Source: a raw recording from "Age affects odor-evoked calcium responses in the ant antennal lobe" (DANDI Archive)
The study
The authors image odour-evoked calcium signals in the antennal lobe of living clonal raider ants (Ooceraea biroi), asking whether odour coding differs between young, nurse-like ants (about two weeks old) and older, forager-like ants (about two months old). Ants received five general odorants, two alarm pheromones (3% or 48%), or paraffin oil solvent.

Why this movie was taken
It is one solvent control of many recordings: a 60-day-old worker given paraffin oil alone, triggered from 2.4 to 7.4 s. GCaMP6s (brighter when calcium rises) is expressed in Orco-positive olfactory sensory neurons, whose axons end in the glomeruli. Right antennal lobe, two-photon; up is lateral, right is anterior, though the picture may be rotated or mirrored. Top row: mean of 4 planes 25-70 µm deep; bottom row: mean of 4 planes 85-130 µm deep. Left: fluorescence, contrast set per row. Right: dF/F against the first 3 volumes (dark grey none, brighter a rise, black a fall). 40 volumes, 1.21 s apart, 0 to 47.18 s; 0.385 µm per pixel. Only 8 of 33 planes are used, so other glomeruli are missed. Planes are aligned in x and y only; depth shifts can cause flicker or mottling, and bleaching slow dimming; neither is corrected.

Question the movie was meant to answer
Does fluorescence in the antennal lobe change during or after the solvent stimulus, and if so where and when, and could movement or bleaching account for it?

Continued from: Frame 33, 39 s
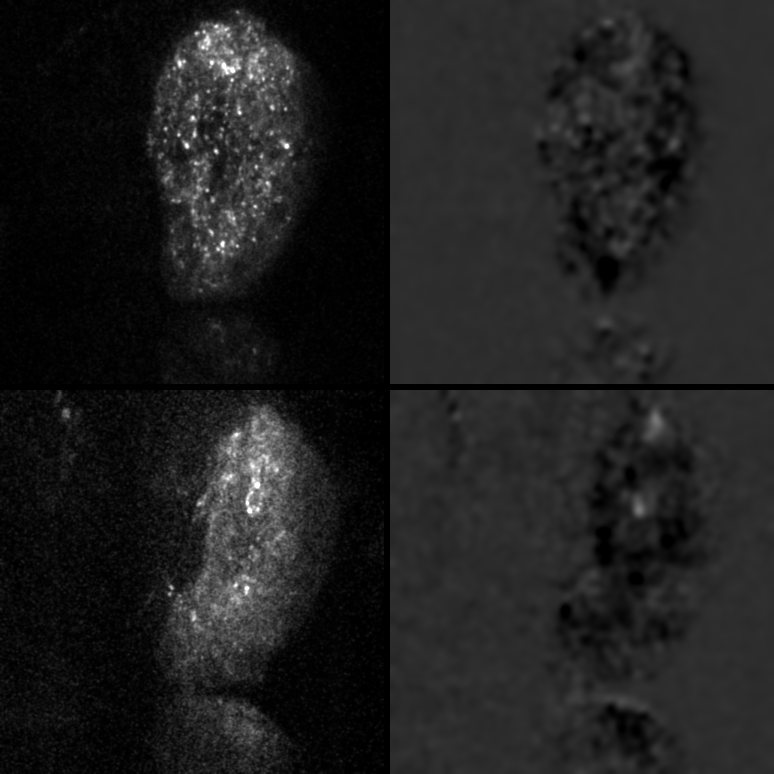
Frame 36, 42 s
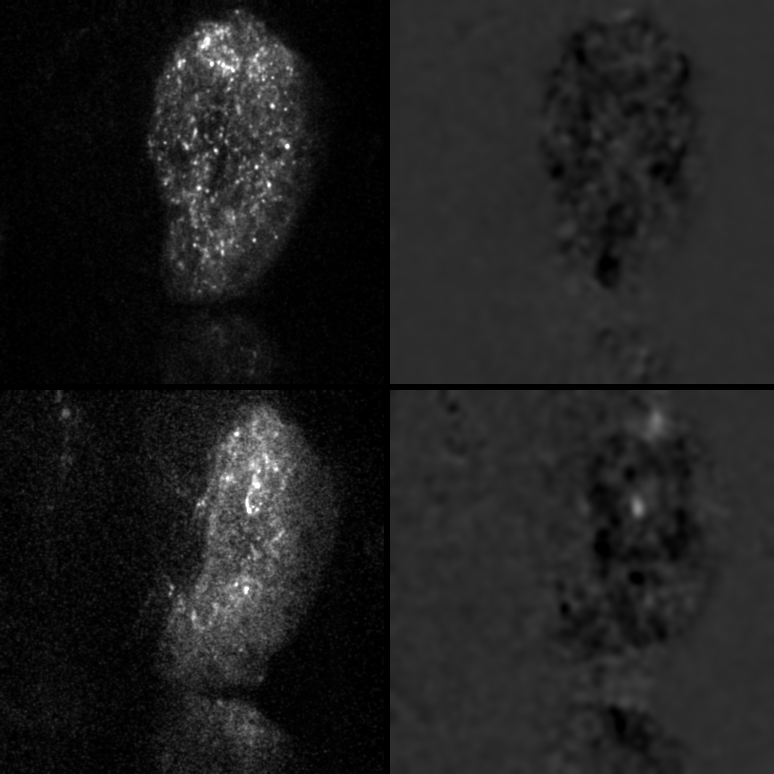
Both depths of the right lobe settle between 40 and 41 s, and the sensory terminals still show no odour-like response almost 35 s after the solvent ended. The shallow mosaic that returned at 39 s holds through 40 s, then collapses within one volume: scattered rises vanish, flanking falls ease and the medial dark spot shrinks. The deep falls ease in the same step, and the deep lobe's mean signal recovers from about 10% to 7% below baseline. Calcium clearance might remove the rises but would not refill the falls, and bleaching does not recover, so this is probably another reversible displacement. What remains at 42 s in the shallow lobe is a milder, more even fall of about 8%, like that seen at 36 to 38 s, to which bleaching may contribute.

The opposite lobe changes little: the thin rise at its near edge weakens slightly by 42 s, but the falls behind it remain.

The deep lateral patch stays. It dips at 41 s and is compact and bright again at 42 s, while its axonal loop opens into a hook as one side fades. Partial loss of the loop fits a small depth or tilt change; weak spontaneous input remains possible. The lateral-tip rise persists.

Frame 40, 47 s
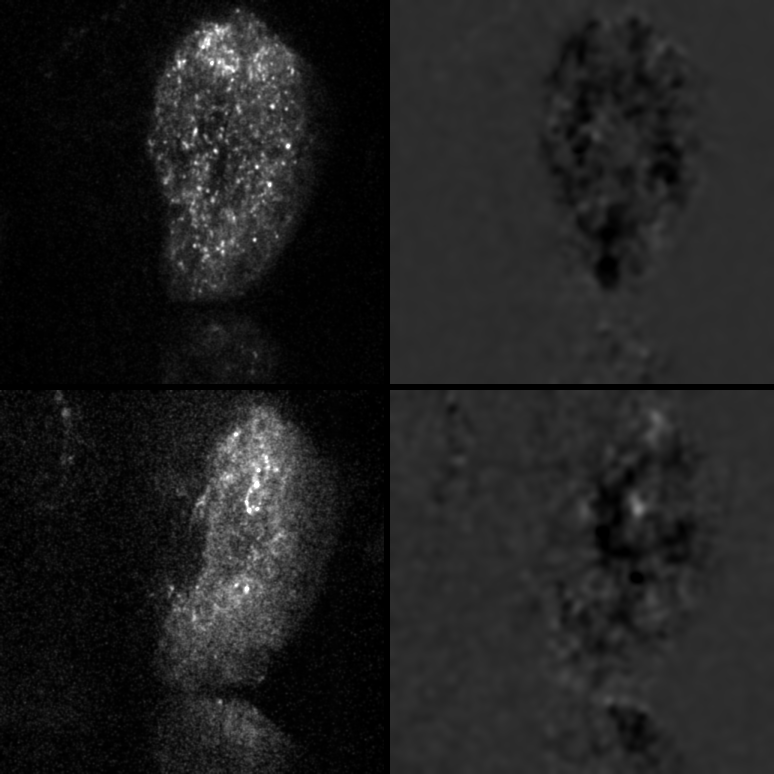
The sensory terminals reach the end of the trial without a clear odour-like calcium response, almost 40 s after the solvent ended, while the right lobe keeps making small shifts. Its two depths now part ways. The deep lobe keeps brightening overall, from about 7% below baseline at 42 s to under 6% by the end, a recovery that bleaching cannot produce, even as dark patches stay concentrated posterior and medial to the lasting lateral patch. The shallow lobe stays about 8% down and fairly even.

A small rise at the deep posterior margin appears at 44 s, fades at 45 s, peaks at 46 s and weakens again. It lies near edge puncta and beside deep falls, so tissue displacement is likelier than receptor input. The shallow medial dark spot also shrinks at 45 s and returns by 46 s, too reversible for bleaching.

The deep lateral patch and lateral-tip rise persist, probably through slow drift, though weak spontaneous input to the patch remains possible. Fluorescence therefore changed throughout the trial, but no change was both glomerulus-like and locked to the solvent; the nearest was the small shallow medial rise of about 5 to 15 s. Movement explains most of it; bleaching may add to the lasting falls. Glomeruli outside the imaged planes remain untested.

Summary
Orco-positive sensory neurons carry odour signals from the antenna to antennal-lobe glomeruli, where spikes admit calcium and trigger transmitter release. GCaMP6s therefore reports the lobe's sensory input, and an odour should brighten particular glomeruli. With nearly odourless paraffin oil (2.4 to 7.4 s), the terminals showed no clear response. Faint deep patches at 4 to 5 s mostly faded by 6 s, while the solvent was still on, and lay among equal falls. One small shallow medial rise, about 8 by 5 µm, appeared near 5 s, held at about 24% to 8 s and was almost gone by 17 s. A deep lateral patch, distinct from 12 s, and a lateral-tip rise, building from 16 s and jumping at 19 s, lasted to 47 s. The shallow lobe appeared to shift abruptly near 7, 19, 23 and 31 s, each time into nearly the same mosaic, with partial returns near 10, 22, 30, 33, 36 and 41 s. By 47 s shallow puncta again resemble those at 0 s, yet the lobe is about 8% dimmer, so bleaching or lower resting calcium may contribute besides displacement. The deep lobe fell about 10%, then recovered to about 6% below baseline.

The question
Fluorescence changed during and after the solvent, but no change was clearly a solvent response. In the same ant, the alarm pheromones 4-methyl-3-heptanone and 4-methyl-3-heptanol (48%) each filled deep patches about 9 to 13 µm long, visible by 6 to 8 s and lasting to about 30 s. Sites in this trial matching those in the right lobe showed no comparable rise. So a response of that size in these planes would have been seen. The small shallow rise is the only stimulus-timed candidate; it covers about half the area of an alarm patch and sits beside a fall, so I favour focus change, but weak input is possible. Airflow alone can drive bee glomeruli [PMC8691435]. The deep patch and lateral-tip rise began later than the alarm responses and never decayed. The 7 s mosaic recurred at 19 and 31 s without solvent, which favours movement. Bleaching cannot explain rises or recoveries, but may explain much of the even shallow dimming. Movement could still hide weak or brief input, and most planes are missing.

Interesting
1. Axons in the deep lateral lobe form a loop, already faint at 0 s, that is brighter at 33 and 47 s. It may border a glomerulus, and its rise could be drift or weak spontaneous input; I favour drift, with moderate confidence. Co-imaging a calcium-insensitive fluorophore, or silencing the antenna, would separate them.

2. The shallow lobe revisits one displaced position in quick steps, and at 36 to 39 s it left and rejoined that position with little change at depth, suggesting tilt or deformation. Muscle, gut or haemolymph pumping could drive this. I am fairly sure of movement, unsure of its source. Faster volumes with simultaneous video of mouthparts and abdomen would test it.

3. The shallow medial end holds a dark spot, strong at 24, 33 and 47 s, that shrinks and returns. Local deformation is likeliest; a local fall in terminal calcium is speculative, although fly receptor terminals do receive presynaptic GABA inhibition [PMC4994068]. Three-dimensional registration with a reference fluorophore, then blocking GABA receptors, would distinguish these.

